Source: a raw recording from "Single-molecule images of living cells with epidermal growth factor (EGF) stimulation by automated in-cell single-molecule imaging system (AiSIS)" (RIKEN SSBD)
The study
The deposit holds one short movie per well from the inner 60 wells of a 96-well plate, apparently imaged in sequence on one day; 33 wells are available. In the group's paper on this system, serum-starved CHO-K1 (Chinese hamster ovary) cells expressing human EGFR-GFP were found, focused and imaged automatically, and a robot added EGF or mock solution.

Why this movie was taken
It is one field from well B6 (inferred from the file name) in that automated series. Grey is EGFR-GFP in the basal plasma membrane, seen by TIRF with 488 nm light; label and optics are inferred from the paper. A spot may be one receptor, a cluster or unresolved neighbours. Single panel, 37 µm across (0.072 µm per pixel); 100 consecutive frames, 33 ms apart, 0 to 3.3 s. EGF dose or mock, and time since addition, are unknown; no addition is recorded during the movie. The movie was scaled to 8 bits, lightly smoothed and shown at one fixed contrast, without time binning or photobleaching correction. Brightness cannot be compared between movies, and the brightest spots may be clipped.

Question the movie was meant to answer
How are EGFR-GFP spots distributed on the basal membrane, and how do their positions and brightness behave over 3.3 s?

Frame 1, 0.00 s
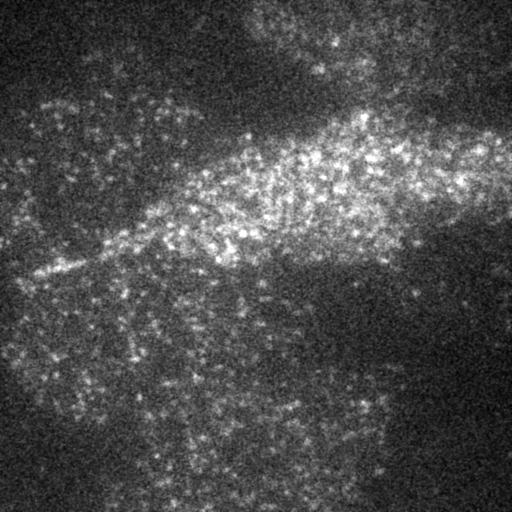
The basal membranes of several CHO-K1 cells carry human EGFR-GFP, a receptor tyrosine kinase that sits in the membrane as a mobile protein. CHO cells make little or no EGFR of their own, so these receptors behave largely without an endogenous pool. In other work, resting EGFR diffuses as a mix of monomers and some preformed dimers. EGF binding favours dimers and larger assemblies, the kinases phosphorylate each other's tails, adaptors such as Grb2 bind, and receptors slow down, cluster and enter clathrin-coated pits. Spot movement reports receptor mobility, and spot brightness reports roughly how many receptors share a spot.

At this first moment, one elongated cell holds receptor so densely that its spots merge over a continuous haze, and its membrane narrows at one end into a thin process. Its neighbours carry sparser, better separated spots, probably because transient expression or clone-to-clone variation gives them less receptor, although looser contact with the glass would also dim them. Dark regions between them are bare glass or membrane lifted out of the evanescent field. Spots differ in brightness, and the brightest in the dense cell could be clusters, coated pits or just overlapping receptors. One frame cannot reveal mobility or whether EGF has acted.

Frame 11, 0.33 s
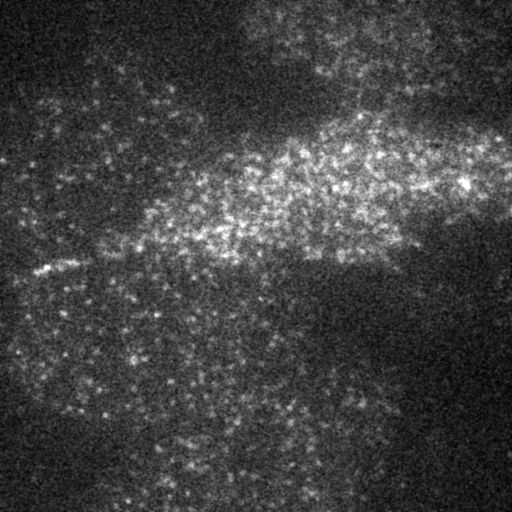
EGFR-GFP is mobile in the basal membrane. Within a third of a second, the receptors have reshuffled so much that only about 15% of distinct spots in the dense cell still have a spot at their earlier position, against about 4% expected by chance, while the outlines of the cells hold still. The cells are therefore not moving, and the change fits lateral diffusion: at the roughly 0.1 µm²/s reported for resting EGFR-GFP in CHO cells (PMC6650801), a receptor would travel about 0.4 µm in this time, close to the spacing between spots here. Overlapping receptors, GFP blinking and bleaching add to the turnover.

Some sites are steadier. A small group in the sparse cell below the thin process stays near its position, and a compact patch in the wider right arm of the dense cell, already bright at 0.00 s, gains about half again in brightness by 0.27–0.33 s. These could be confined receptors, coated pits or chance encounters, and do not show EGF action. The dense cell dims by roughly 15%, most simply through photobleaching; internalization would be too slow.

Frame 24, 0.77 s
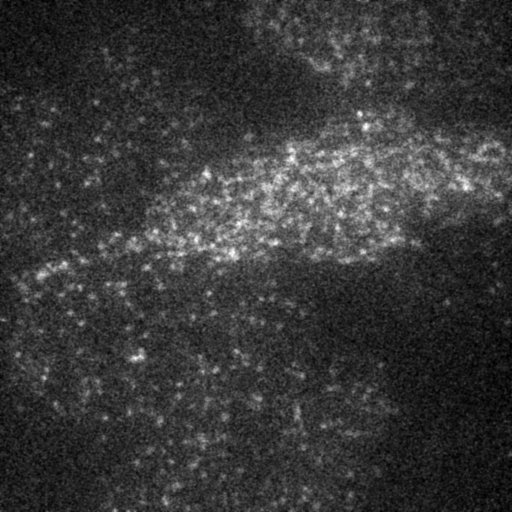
EGFR-GFP keeps mixing within the basal membrane while the cells' footprints hold still. Nearly every spot in the dense cell has been replaced again. The thin process makes this easier to see: its short bright streak breaks into a row of separate beads and loses about half its excess signal since the start, while the dense cell has lost only about a quarter. The faint stretch between the streak and the cell body does not gain signal, so the process is emptying rather than filling. Receptors diffusing off the narrow strip would add to bleaching there, although small changes in contact with the glass could contribute.

A minority look confined. The group in the sparse cell below the process stays within about half a micrometre, its members shifting and changing in brightness, and its steadiest member wanders less than 0.1 µm, where a free receptor would probably have gone several times further. A coated pit or cytoskeletal corral could hold it. The bright site in the dense cell's right arm also persists, but it loosens into several spots and fades; receptors separating, leaving or bleaching would each do this. The dense cell's continued gradual dimming still fits bleaching, and nothing here reveals EGF action.

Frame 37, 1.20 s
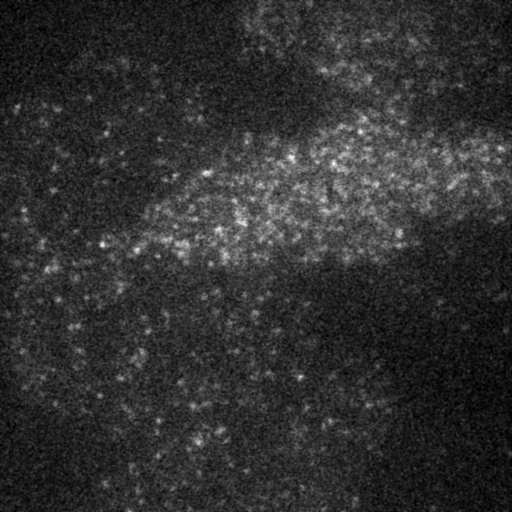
EGFR-GFP continues to diffuse and mix in the dense cell, but a few sites on its upper margin now stand out as confined. Two stay within roughly 0.2 µm while most spots around them turn over, and their brightness rises and falls without a steady gain. A free receptor would typically move about 0.5 µm in this time, so receptors are probably tethered or repeatedly captured there, perhaps at coated pits, adhesions or small membrane folds.

Elsewhere, persistence weakens. The group in the sparse cell keeps its position but fades into a faint, loose patch, although its steadiest member stays detectable, and the right-arm site is no longer prominent. The thin process thins out to scattered spots and keeps only about a fifth of its initial excess signal, far less than the dense cell keeps, so bleaching alone is unlikely to explain its loss.

A tiny dark slit within the dense cell deepens by 1.07–1.20 s. A weak dip lay at the same place from the start, so a fixed feature, such as membrane lifted or folded away from the glass, fits better than a chance gap. Signal falls across all cells, still as expected for bleaching; fixed outlines argue against retraction, and there is no clear sign of growing clusters.

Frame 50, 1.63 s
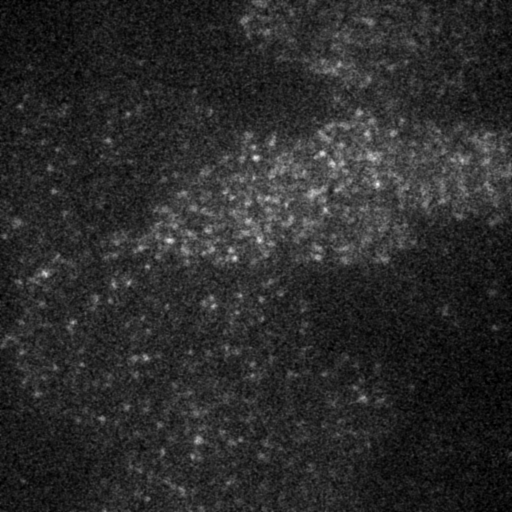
EGFR-GFP keeps mixing across the dense cell, and the two margin sites noted earlier prove temporary. One is lost from prominence by 1.27 s; the other weakens over the next few frames and is barely distinguishable by 1.63 s. Between them, another margin spot flares at one place from about 1.27 to 1.37 s and is gone soon after. Such short stays suggest brief trapping or chance overlap, ended by receptor escape, blinking or bleaching, rather than stable clusters; in other cells EGFR switches between free, confined and immobile states on a scale of about a second, with or without ligand-driven changes in those times (PMC4648588).

Some sites do last. In the sparse cells, one spot far below the dense cell is again bright in the same place, and the fading group under the process now shows as a pair at its old position. Coated pits or cytoskeletal corrals could be retaining or recapturing receptors there.

The dark slit stays at the same point, so a fixed membrane feature, such as a fold or lifted patch, remains likelier than a chance gap. Dimming within unchanged cell outlines still fits bleaching, and EGF action remains undetermined.

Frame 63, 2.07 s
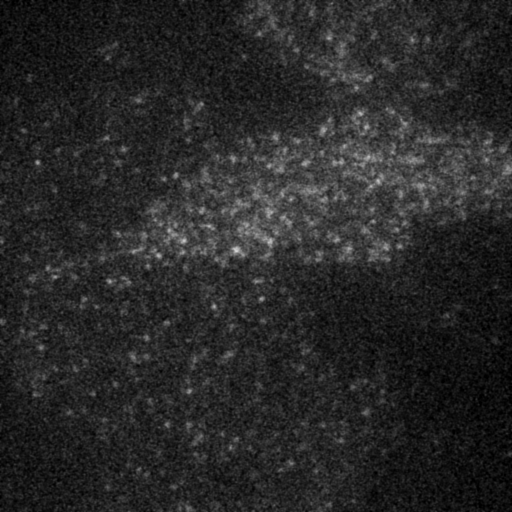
EGFR-GFP still remixes across the dense cell, but the sparse cells now show some receptors that are nearly immobile. Two spots in the cell below the dense one hold within about 0.05 µm over the whole 0.43 s, where free receptors should have wandered about half a micrometre. Under the thin process, one member of the earlier pair also stays in place while its partner dims, disappears for moments and returns at the same spot. These receptors are probably held at coated pits, corrals or attachment sites. Other spots nearby drift by half a micrometre or more, so mobile and immobile receptors share the same membrane. The bright site far below holds its position until about 1.93 s, then fades to a faint smear, so retention there may be weakening, or its GFP bleaching.

In the dense cell, a bright spot toward the upper neighbour lasts from 1.87 to 2.00 s and then weakens, another brief trapping or overlap. The dark slit becomes shallower from about 1.87 s, as if receptors spread partly across it, while an elongated receptor-rich patch beside it persists. Neither reveals EGF action.

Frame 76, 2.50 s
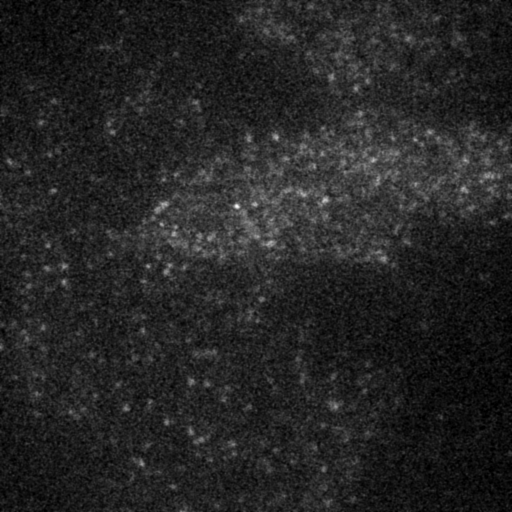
EGFR-GFP continues to mix and bleach, but the dense cell gains a distinctive immobile spot. A compact, very bright site is absent at 2.23 s, faint at 2.27 s and at nearly full brightness by 2.30 s, then unmoved through 2.50 s, where a free receptor would typically have wandered about 0.3 µm. So sudden an onset argues against gradual clustering; a receptor-rich vesicle reaching the membrane, recovery of dark GFP or a fluorescent particle could explain it, and EGF need not be involved.

On the dense cell's upper margin, several sites return to or keep the same positions, including a pair about 2 µm apart. Single stays are brief, but fixed adhesions, folds or coated pits could repeatedly capture different receptors there. The site far below, faint at 2.07 s, also brightens again within about 0.3 µm of its old position, as recapture would allow.

Under the thin process, one immobile receptor site remains faintly in place while its neighbour is gone. The process itself is hard to follow at any instant, yet summed over about a third of a second it remains a thin line, so it is depleted of fluorescent receptor rather than gone.

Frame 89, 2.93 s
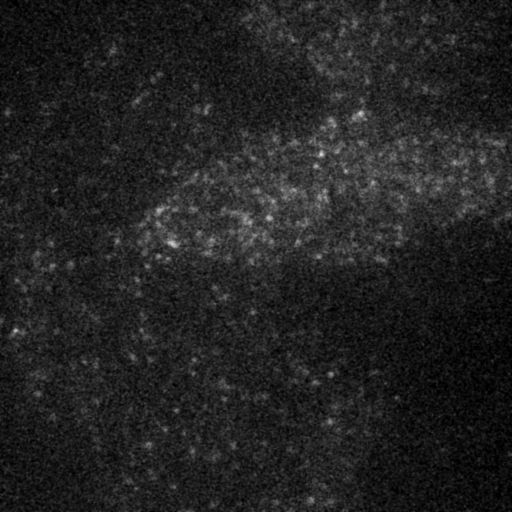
The immobile bright site in the dense cell ends as abruptly as it began: it holds position and brightness through 2.87 s, is nearly gone at 2.90 s and absent at 2.93 s, after almost 0.6 s. No lasting halo or brighter patch spreads from it, so receptor release by vesicle fusion looks less likely. It is at least two to four times brighter than the sudden losses seen at other fixed spots, and shows no intermediate steps. A single blinking GFP is therefore unlikely, and several would have to switch together; a compact vesicle or particle arriving and leaving as a unit fits better, though the source is not identified.

A fixed spot in the sparse cell behaves more as one or two GFPs should: it goes dark at about 2.60–2.70 s, is back at the same place by 2.77 s and is gone again by 2.93 s. GFP blinking on a held receptor, or loss and quick recapture, would do this.

Beside the upper neighbour, one margin site has roughly tripled in brightness since 2.67 s, supporting recurrent capture by a fixed adhesion, fold or coated pit. A short receptor-rich streak beside the slit keeps its place, and a spot near the narrow end holds from about 2.73 s. Elsewhere EGFR-GFP keeps remixing, and these local events do not establish an EGF response.

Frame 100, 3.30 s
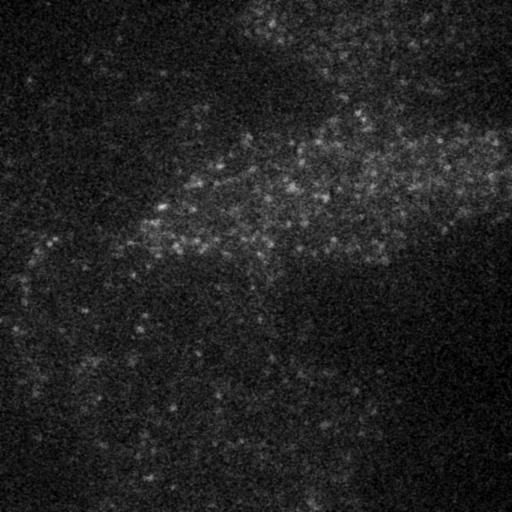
EGFR-GFP still remixes across most of the dense cell, but its upper margin toward the narrow end now repeatedly holds receptor at fixed places. One site, glimpsed at 3.00 s, is back from 3.13 s, peaks at 3.20 s and fades in place by the end; another nearer the narrow end flares at 3.20–3.23 s. Brightening and fading at unchanged positions fits transient capture at adhesions, folds or coated pits, although blinking and overlap remain possible. Beside the upper neighbour, the recurrent site stays bright and ends as two close spots, so it probably held more than one receptor.

The sparse cell repeats the pattern: the site under the thin process, tracked since the start, brightens to about 3.20 s without moving and then dims. Beyond the narrow end, receptors form a curved, beaded row about 5 µm long from 3.13 s. Scattered spots still mark the process beside it on a different line, so the row probably follows the sparse cell's edge.

Across the 3.3 s, mobile receptors coexist with a confined minority while bleaching dims the population. Some sites gain receptor for about half a second, but neither cell-wide cluster growth nor a distinct EGF response is evident.

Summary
EGFR-GFP moves through the basal membrane of CHO-K1 cells, and a minority is held, or repeatedly caught, at fixed places. From 0.00 s, one cell carries densely packed receptors while its neighbours carry sparser spots, probably reflecting unequal expression, although glass contact also matters. By 0.33 s most spots have reshuffled within unchanged cell outlines, as lateral diffusion would do, and mixing continues to 3.30 s.

The confined minority lasts. One site in the sparse cell under the thin process shows receptor in nearly every frame, dimming and then brightening again at 3.03–3.20 s, and two sites on the dense cell's upper margin are occupied far more often than chance, probably through capture at pits, adhesions or folds. A dark slit in the dense cell keeps one position throughout, so it is probably membrane held off the glass. Another immobile spot switches on by 2.30 s and is gone by 2.93 s. Most cells lose more than half their signal, most simply through photobleaching. Nothing distinguishes resting from EGF-stimulated receptors.

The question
The movie answers this partly. Receptors form dense, overlapping spots in one cell and sparse spots in its neighbours (0.00 s). Only about 15% of distinct spots keep their place from 0.00 to 0.33 s in the dense cell; across the movie about 5–10% have a spot at the same place one to two seconds later, against 1–4% by chance. Tracked spots in the sparse cells give a mean mobility near 0.1 µm²/s, close to resting EGFR-GFP in CHO cells, where about 14% was immobile (PMC6650801). Brightness falls overall, with local flares and abrupt losses; one margin site triples over the last 0.7 s, but cluster growth is not general.

The mobility figure is rough, because neighbouring frames share signal and fast receptors are lost from tracks; overlap prevents receptor counts in the dense cell. After EGF that study found only a transient, roughly twofold slowing, so with dose and timing unknown and no paired control, this movie cannot test EGF's effect.

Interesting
1. Two margin sites about 8 µm apart show receptor near the same places in roughly 98% and 82% of frames, against about 4% for a typical margin position. I am confident of the recurrence, but not of capture or its cause. Co-imaging clathrin, paxillin and a plain membrane marker would separate pits, adhesions and folds.

2. The immobile spot at 2.30–2.87 s starts and ends within about two frames and is at least two to four times brighter than the single losses at other fixed spots. One blinking GFP is therefore unlikely; a briefly docking vesicle, a particle, or several GFPs switching together remain. A vesicle marker, a HaloTag dye on EGFR and untransfected cells would help.

3. The bright streak in the thin process loses half its excess signal by 0.77 s and most of it by about 1.3 s, faster than the dense cell dims, yet a faint line remains to the end. Receptors diffusing away, limited resupply or lifting could add to bleaching; confidence is moderate in the loss, low in the cause. The curved row from 3.13 s lies on a different line, probably a sparse cell's edge. A membrane dye and local FRAP would test this.

